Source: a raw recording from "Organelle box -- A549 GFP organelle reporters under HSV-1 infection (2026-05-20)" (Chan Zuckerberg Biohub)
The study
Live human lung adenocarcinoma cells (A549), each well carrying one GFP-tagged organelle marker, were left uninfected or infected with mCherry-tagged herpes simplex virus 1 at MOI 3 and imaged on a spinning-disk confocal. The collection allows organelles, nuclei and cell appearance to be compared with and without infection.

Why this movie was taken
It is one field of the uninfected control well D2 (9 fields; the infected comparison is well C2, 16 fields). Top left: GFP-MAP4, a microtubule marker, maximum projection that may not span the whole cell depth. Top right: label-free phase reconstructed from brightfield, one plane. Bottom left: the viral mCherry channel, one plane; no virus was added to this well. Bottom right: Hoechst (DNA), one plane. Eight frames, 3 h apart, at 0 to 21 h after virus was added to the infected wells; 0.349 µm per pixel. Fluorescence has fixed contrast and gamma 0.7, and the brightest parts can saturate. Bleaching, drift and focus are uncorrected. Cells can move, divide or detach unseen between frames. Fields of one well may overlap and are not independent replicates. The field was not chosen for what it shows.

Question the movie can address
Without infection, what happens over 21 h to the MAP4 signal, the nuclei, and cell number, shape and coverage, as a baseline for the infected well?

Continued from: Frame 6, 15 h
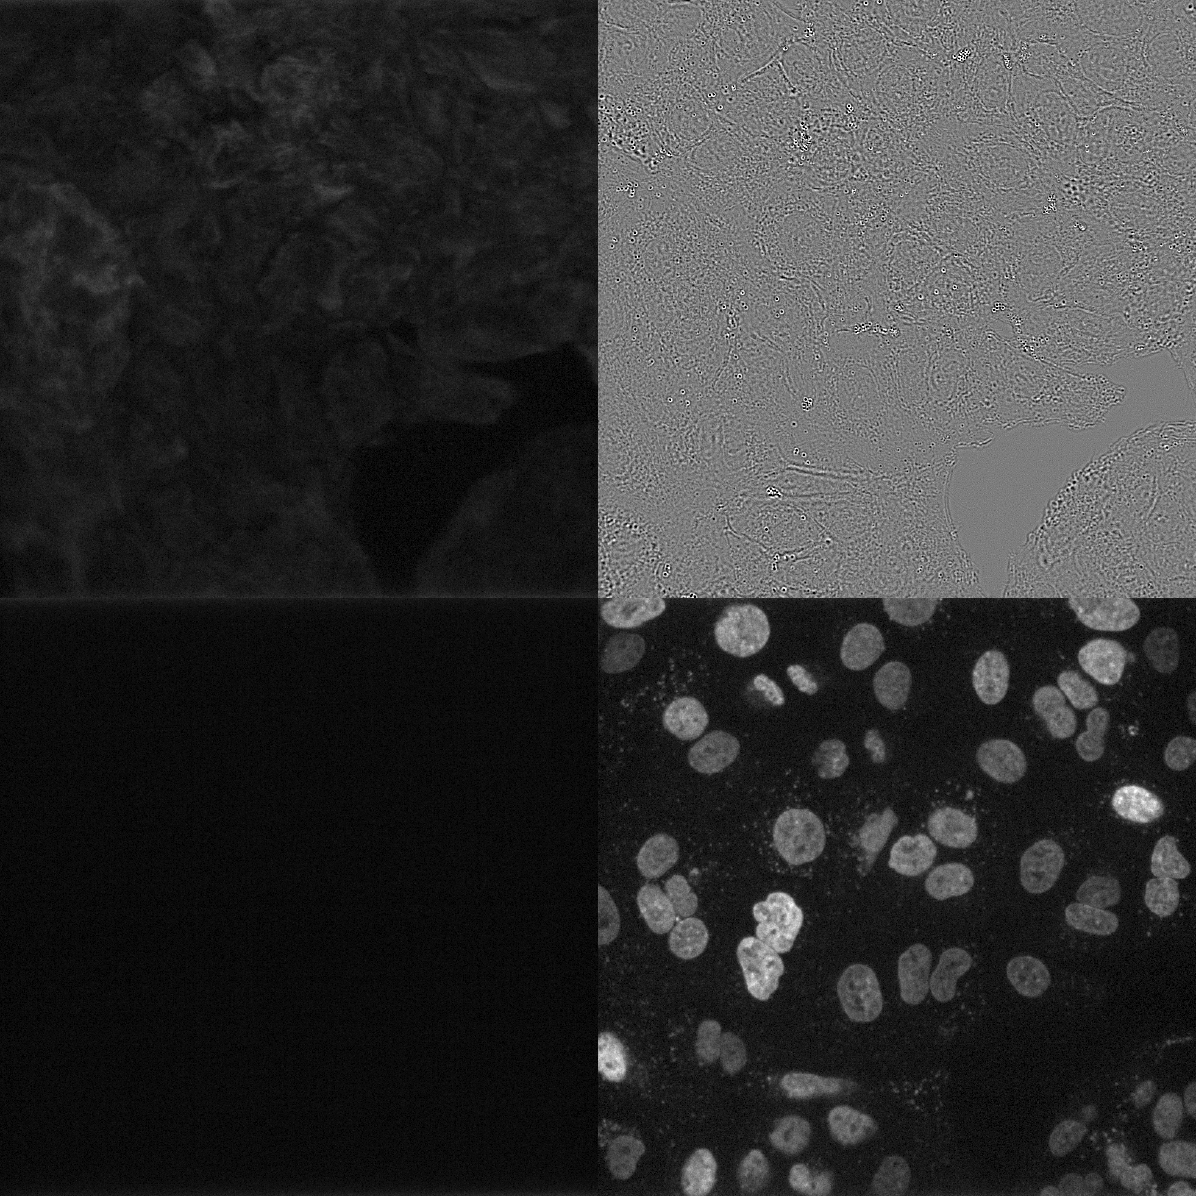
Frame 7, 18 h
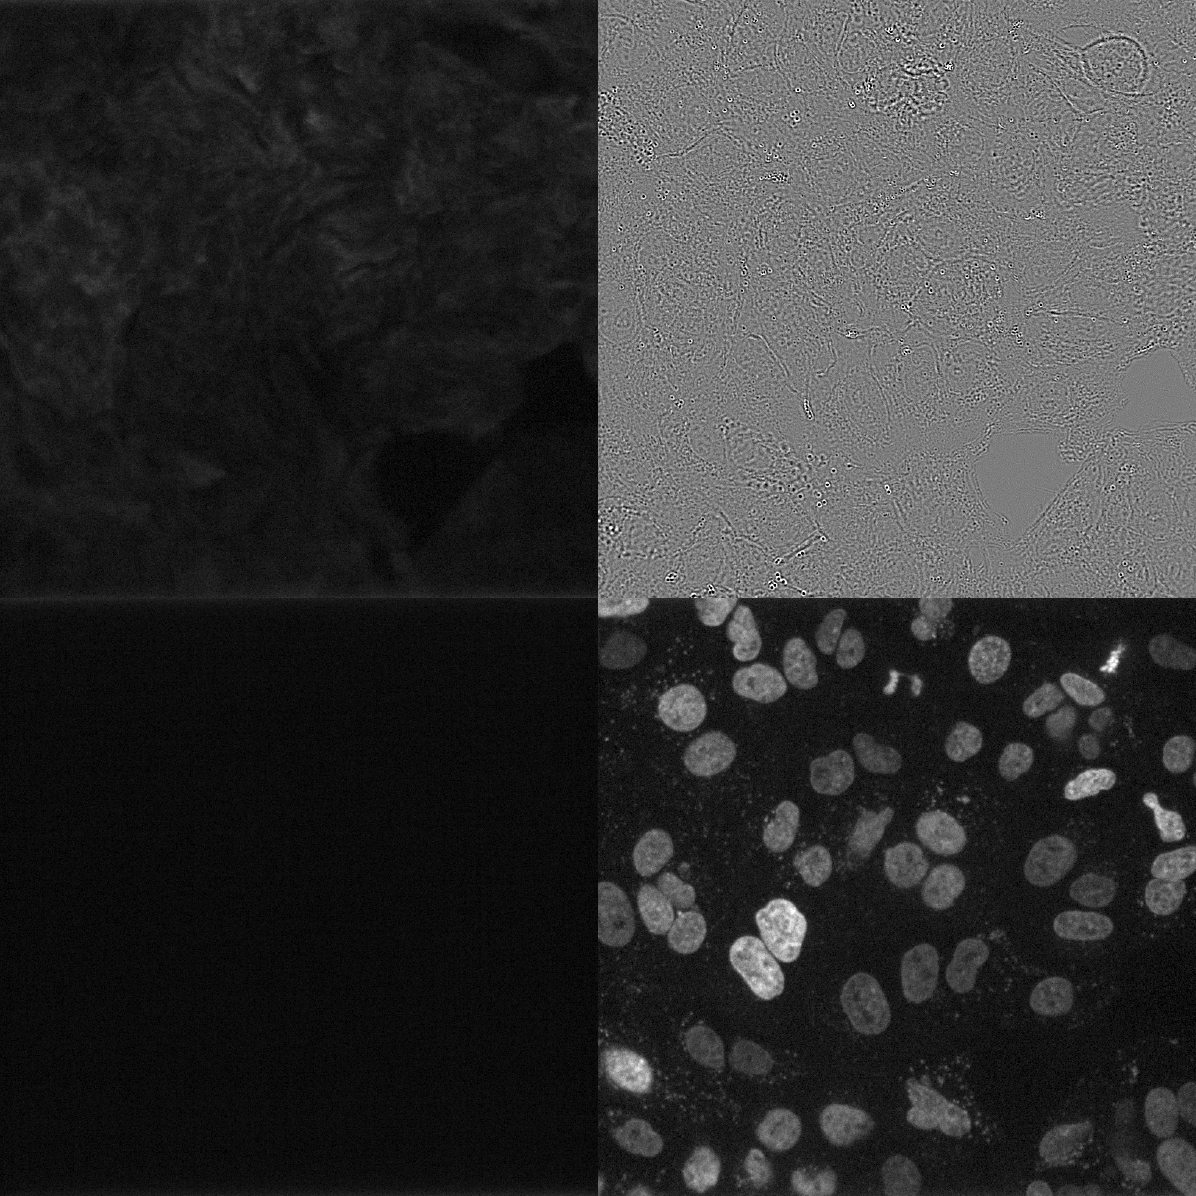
The uninfected cells divide faster than they are lost, and the gap is closing. The separated DNA bars seen in the upper sheet at 15 h are replaced by two interphase nuclei, and the unequal pair below has become two more similar smooth nuclei, supporting focus as the cause of that mismatch. Two large nuclei elsewhere have each been replaced by two smaller ones, so those mitoses probably ran entirely within 3 h.

Near the upper right edge, a cell has rounded up around a bright DNA bar, most likely metaphase, with fibres still anchoring it to its surroundings. To its left, two small condensed DNA masses remain joined by a thin strand, probably an anaphase chromatin bridge, a segregation error common in aneuploid lines.

The projecting cell now touches the opposite island, and the margins meet below, splitting the channel into smaller gaps. GFP-MAP4 remains dim, but its curved fibres persist, again arguing against microtubule loss. mCherry stays empty.

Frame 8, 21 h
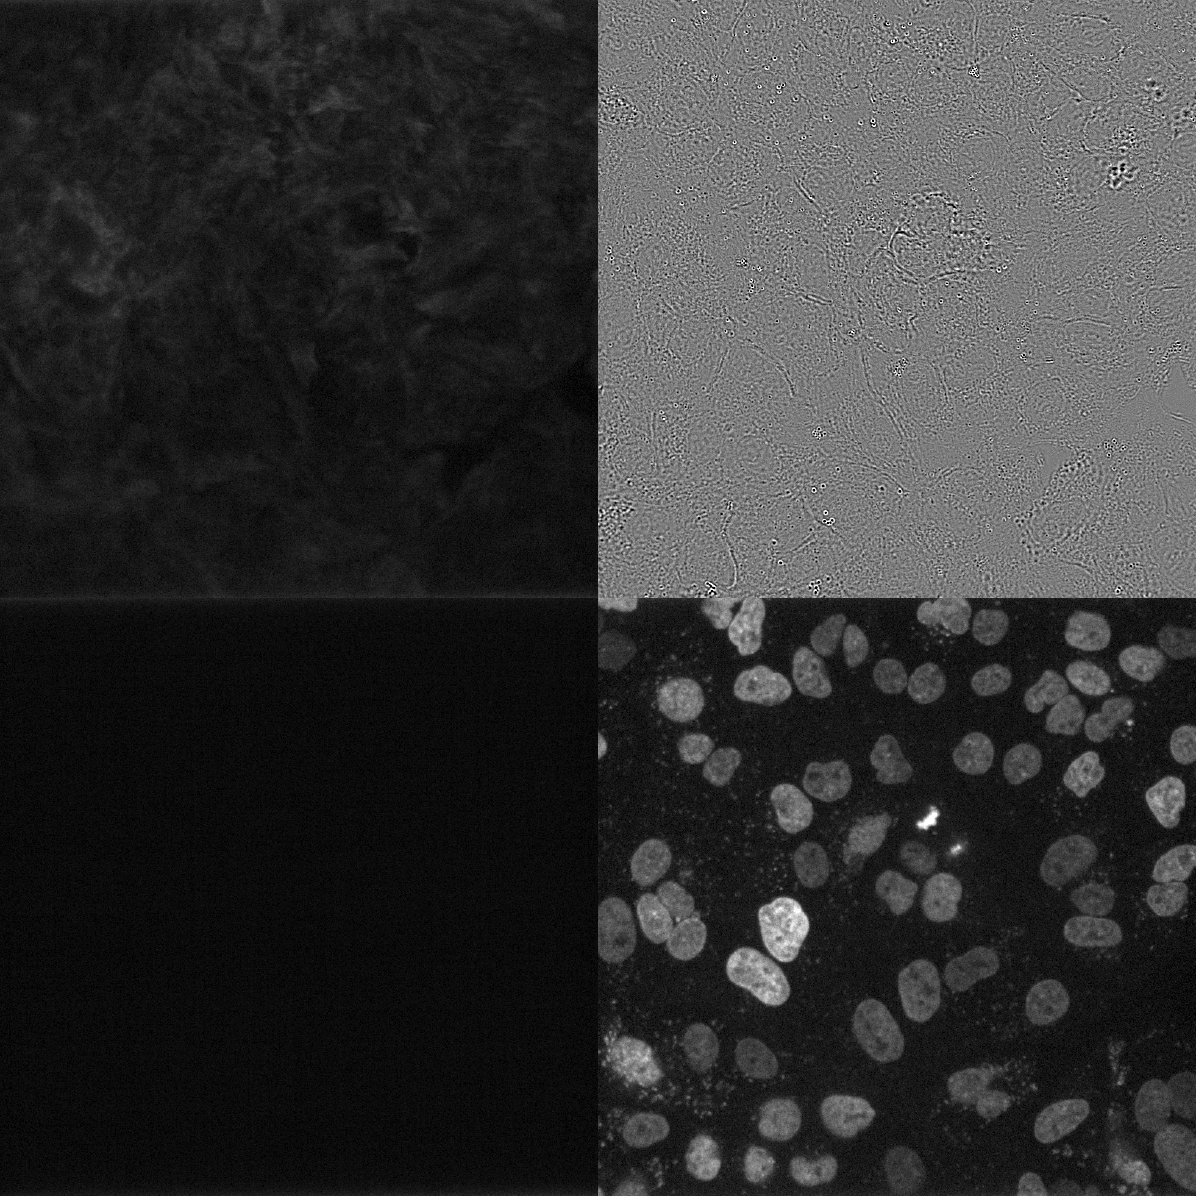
The uninfected cells are still dividing, and they have almost closed the sheet. Near the upper right edge, the rounded cell has flattened and two interphase-like nuclei replace its metaphase bar. The anaphase masses to its left have become two smooth, adjacent nuclei. No strand shows between them, so the suspected bridge has resolved or is too thin to see. In the upper sheet, at least two large nuclei have each given way to a smaller pair, probably mitoses completed within 3 h.

Near the centre, one oval nucleus has become two unequal, very bright DNA masses inside a ruffled outline. Their parallel orientation suggests anaphase or telophase with one set out of focus, but apoptotic fragmentation is possible.

Nearly eighty nuclei now replace the initial fifty or so, though migration may contribute, and spreading margins leave only small gaps. GFP-MAP4 is fibrous and no dimmer than at 18 h, and mCherry is empty. This control baseline is therefore proliferation, sheet closure and persistent microtubule arrays, with fluctuations in brightness that infection need not cause.

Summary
A549 cells combine spreading with repeated division to turn an incomplete epithelial sheet into a nearly closed one. From 0 to 6 h, cells flatten and fill narrow channels. The sheet then advances along the lower gap, the projecting cell meets the opposite island at 18 h, and only small spaces remain at 21 h. Bare area falls from about 12% at 0 h to 5% at 12 h and 2% at 18 h.

Divisions are seen as rounded cells and DNA bars at 6, 12 and 18 h, and as separating DNA sets at 12, 15 and 18 h. Daughter nuclei follow within 3 h, and cells respread. Nuclei rise from about fifty to nearly eighty, although migration may contribute. If division explained it all, the doubling time would be near 30 h, slower than the 22 h reported for A549 in one study [PMC1368995].

GFP-MAP4 marks the microtubule array, which in other cells supports shape and transport and is rebuilt as a spindle at mitosis. Its fibrous interphase pattern is brightest and clearest at 6 h, falls by about 40% by 18 h and does not fall further at 21 h, while cells stay flat. Focus, projection depth, bleaching or expression are therefore likelier than wholesale microtubule loss. No spindle was resolved. mCherry stays empty.

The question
The movie answers the question partly. Growth and coverage are clear: comparing 0, 12 and 21 h shows more nuclei, less bare space and cells packed into a sheet. Most nuclei remain ovals with nucleoli between divisions, though lobed and ragged ones also occur without virus. Rounding can be mitotic and temporary, as the cell at 12 h and its paired nuclei at 15 h show.

The MAP4 baseline is weaker. Fibres persist, but intensity is low at 0 h, collapses at 3 h, peaks at 6 h at about twice its starting level, then declines. Two other fields of this well collapse at 3 h and recover at 6 h too, and later rise and fall unevenly, so dimming alone should not be called a viral effect. Shape and nuclei discriminate better: in one infected field the cells shrink apart and Hoechst moves to nuclear rims, neither of which happens here. Three-hour sampling misses events, and one unselected field cannot give a well-wide division or death rate.

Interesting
1. Four clustered nuclei near the left edge lie within a region whose GFP-MAP4 is about twice the field median, and none visibly divides from 0 to 21 h while others do. This could be a multinucleate cell or a slow-cycling group; high MAP4 might hinder division, but that is a guess. I am confident of the persistence, not the cause. Test with a membrane dye, EdU and division tracking across GFP levels.

2. Two unusually bright nuclei left of centre are probably daughters of the large bright nucleus that divided between 0 and 3 h. They are deeply lobed from 6 to 15 h, smooth by 18 h, and grow from roughly 240 to 340 µm² by 21 h. Slow reshaping of nuclei that re-formed irregularly is possible; the mother was already bright, so extra DNA or greater Hoechst retention may be inherited. Confidence is moderate. Test with lamin imaging, DNA content measurement and dye-efflux inhibitors.

3. Hoechst-positive specks cluster outside several nuclei throughout. They could be dye in lysosomes, mitochondrial DNA, debris or mycoplasma, which would compromise a control. Their identity is uncertain. Test with lysosomal and mitochondrial markers and mycoplasma PCR.

